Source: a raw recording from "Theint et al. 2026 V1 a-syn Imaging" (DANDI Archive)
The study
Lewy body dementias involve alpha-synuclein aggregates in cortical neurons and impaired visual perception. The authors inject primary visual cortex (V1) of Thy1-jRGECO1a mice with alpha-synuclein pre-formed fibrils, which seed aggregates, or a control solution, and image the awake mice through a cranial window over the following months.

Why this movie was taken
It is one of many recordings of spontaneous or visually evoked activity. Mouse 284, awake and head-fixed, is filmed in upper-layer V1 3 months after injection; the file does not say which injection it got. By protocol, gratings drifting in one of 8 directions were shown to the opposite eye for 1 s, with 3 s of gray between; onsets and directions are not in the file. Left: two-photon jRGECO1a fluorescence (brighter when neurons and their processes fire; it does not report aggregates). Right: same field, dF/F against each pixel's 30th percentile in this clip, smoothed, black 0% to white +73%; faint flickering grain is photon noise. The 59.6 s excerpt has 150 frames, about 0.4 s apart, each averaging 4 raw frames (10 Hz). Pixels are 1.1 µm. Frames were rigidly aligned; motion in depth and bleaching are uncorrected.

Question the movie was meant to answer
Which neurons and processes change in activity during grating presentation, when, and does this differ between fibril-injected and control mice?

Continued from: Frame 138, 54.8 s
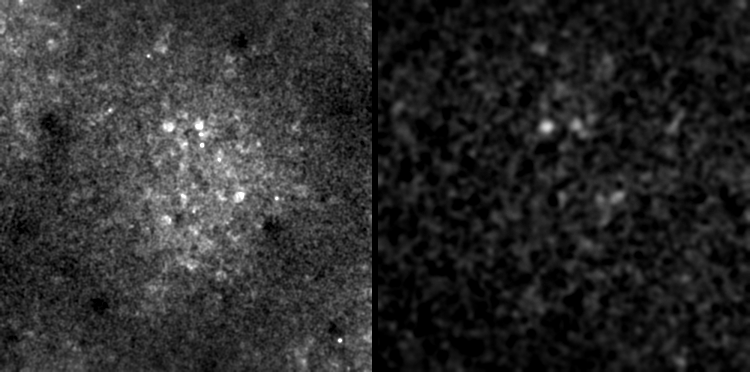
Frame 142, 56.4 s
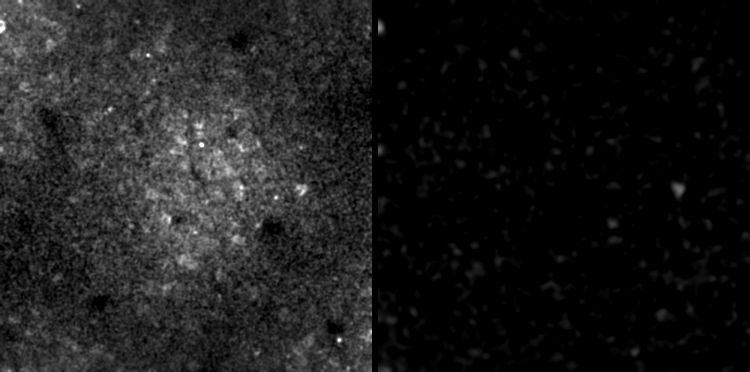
The network separates diffuse drive from somatic firing, then hands activity through a few neurons before another trough. By 55.2 s the two upper-patch somata and the right-side cell have dropped close to baseline, while neuropil stays raised and extends into the lower field, probably shared input that is mostly subthreshold. At 55.6 s a structure beside the vessel right of the patch and the lower-right cluster flare, with weaker firing below the patch and at the upper right. By 56.0 s the vessel-side site has faded and a nearby lower-right patch soma leads, while the cluster and the soma below the patch decay more slowly.

At 56.4 s nearly all neuropil falls below baseline, but a soma right of the patch and one at the upper-left edge brighten, so some cells still spike. The vessels keep the form they had before, so the decline probably reflects withdrawn drive or inhibition, as after the responses at 23.6, 35.6, 40.0 and 43.6 s. The soma below the patch has now responded in 13 of 14 cycles. The cluster, nearly silent for the last two, rejoins on the same beat, so its response probably varies with grating direction or state rather than being spontaneous.

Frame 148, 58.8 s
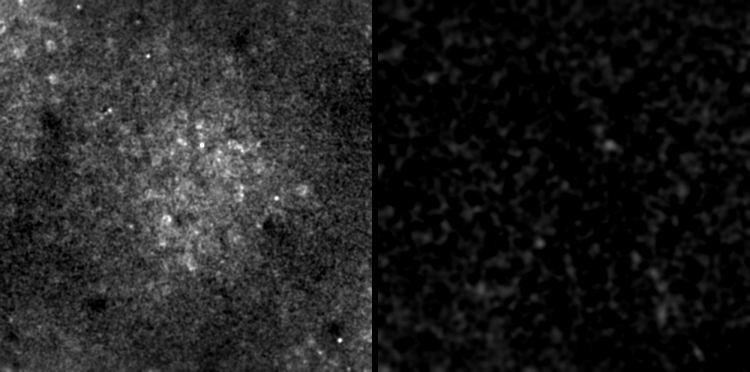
The network leaves its trough through a brief rise in probable shared input, then concentrates its output in a few neurons. At 56.8 s almost the whole field is below baseline, and at 57.2 s only a small cell left of the patch is weakly active. At 57.6 s neuropil rises, most at the lower left, as the first cell of the diagonal row flares at the patch's lower edge, this time without its row partners. It stays intense at 58.0 s while neuropil falls, probably from continued spiking. A vessel-side structure and a soma at the patch's upper left are active too. By 58.4 s the lower cell has dimmed, the upper-left one persists and a mid-patch soma takes over; by 58.8 s all are near baseline, consistent with bursting having stopped and jRGECO1a decaying.

The vessel-side site was last active at 55.6 s, so its return after about 2 s cannot be two onset responses. The row cell fires at the same point of the 4 s cycle as at 25.6 and 49.6 s, about 2 s after the lower-field beat. Two recurrent response times per cycle suggest answers to two parts of the stimulus, though which one is grating onset cannot be told here.

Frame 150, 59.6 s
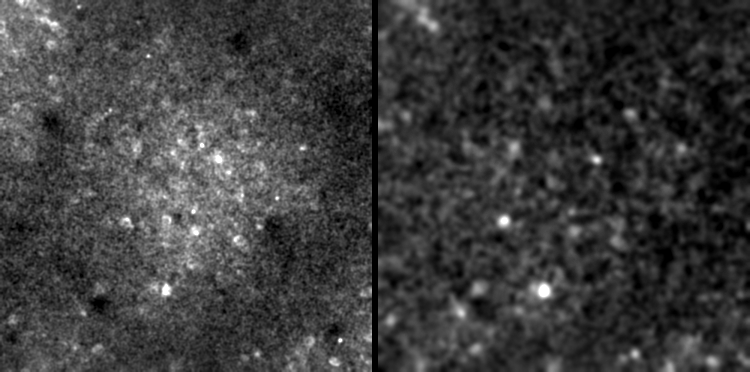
The network goes from near rest into a new bout in two steps, and the recording ends before its decay can be seen. At 59.2 s neuropil rises broadly, most at the left and below the patch, probably shared input, while a soma at the patch's upper left leads and the lower-right cluster begins to respond. By 59.6 s that leader has weakened. A soma below the patch flares intensely and one left of the patch strongly, probably from spike bursts, with an upper-patch cell and upper-left-edge structures joining. Stable bright points do not dim, so the recruitment is probably real rather than a change of depth.

The soma below the patch has now fired in 14 of 15 successive 4 s cycles, missing only the one near 47.6 s, and the lower-right cluster has fired clearly in ten. This rhythm matches the stimulus protocol and makes visual drive very likely for these cells, even without stimulus times. The cluster's extra response at 25.6 s and the many off-beat cells show that later visual responses or spontaneous firing add to it. This clip alone cannot reveal any alpha-synuclein effect.

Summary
In mouse V1, excitatory drive reaches a dense neuropil, but only some pyramidal neurons spike strongly at any moment; jRGECO1a reports the resulting calcium. This network starts near rest at 0.0 s and then alternates quiet with short bouts, usually led by a few somata. Beneath the changing membership runs a 4 s rhythm. One soma below the central patch fires in 14 of 15 successive cycles (4.0, 7.6, 11.6, 15.6, 19.6 s and onward to 59.6 s, weak only near 47.6 s), the lower-right cluster joins clearly in ten, and lower-field neuropil rises with them. Other cells fire between these beats in some cycles, including a diagonal row at 25.6, 38.4 and 49.6 s. Some bursts fit no beat, as at 6.8 s. Cells that outlast their partners, as at 26.0, 44.0 and 50.0 s, probably keep spiking, because the indicator halves in under 0.2 s in other Thy1 mice (PMC6181368). Field-wide troughs of 3-7% often follow the lower-field response (20.4, 24.4, 36.0, 40.4, 44.0, 56.4 s). Stable structures show no loss of focus then, so withdrawn drive or inhibition is likelier than depth motion. The clip ends during a new bout, with no clear lasting trend in activity.

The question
The movie answers much of the first part. It shows which structures change and when, and many follow the stimulus period: about a third of active sites (30 of 90) lock to 4.0 s, about one being expected by chance. No other period from 2 to 9 s stands out. In two black-screen recordings, one from this mouse, 0 and 1 of 90 sites lock; in three other grating recordings, 18, 38 and 5 do. Visual drive is therefore well supported, mixed with spontaneous or arousal-linked firing. The movie cannot say which phase is grating onset, or the direction behind any response, because those times are missing. The fibril-control comparison is not answered: this is one animal of unknown treatment.

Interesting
1. Responses fall at two main points of the cycle. The soma below the patch, the lower-right cluster and lower-field neuropil peak near 3.3-3.8 s of each 4 s cycle, the soma in almost every one. Upper and central cells and the diagonal row peak mostly near 1-2.4 s, in selected cycles. One group may follow grating onset and the other its end, or the lower field may prefer one sign of luminance change, since mouse V1 contains ON/OFF domains (PMC9072422). Confidence is high for the locking, low for the cause. Align traces to stimulus logs and map ON/OFF receptive fields.

2. Neuropil and somatic output can separate: neuropil rises with weak spiking at 15.2, 23.2 and 55.2 s, each one frame before somata fire in the lower field, while somata fire over low or falling neuropil at 8.8 and 38.8 s. Input may build before threshold, or inhibition may gate output. In other mouse V1 work, neuropil answers gratings more reliably than nearby somata (PMC5519560). Confidence is moderate for the separation, low for the cause. Test with faster volumetric imaging and interneuron recordings.

3. Several sharp points, about 4 µm wide, persist throughout without following bouts. jRGECO1a is known to accumulate in lysosomes in V1 neurons (PMC4846379) and in Thy1 lines (PMC6181368), which is the likely identity; pigment remains possible. Some saturate the display, so their steadiness is only partly tested, and a small structure beside a vessel does flare. Confidence is moderate. Test with spectral imaging and LAMP1 staining, comparing treatments.

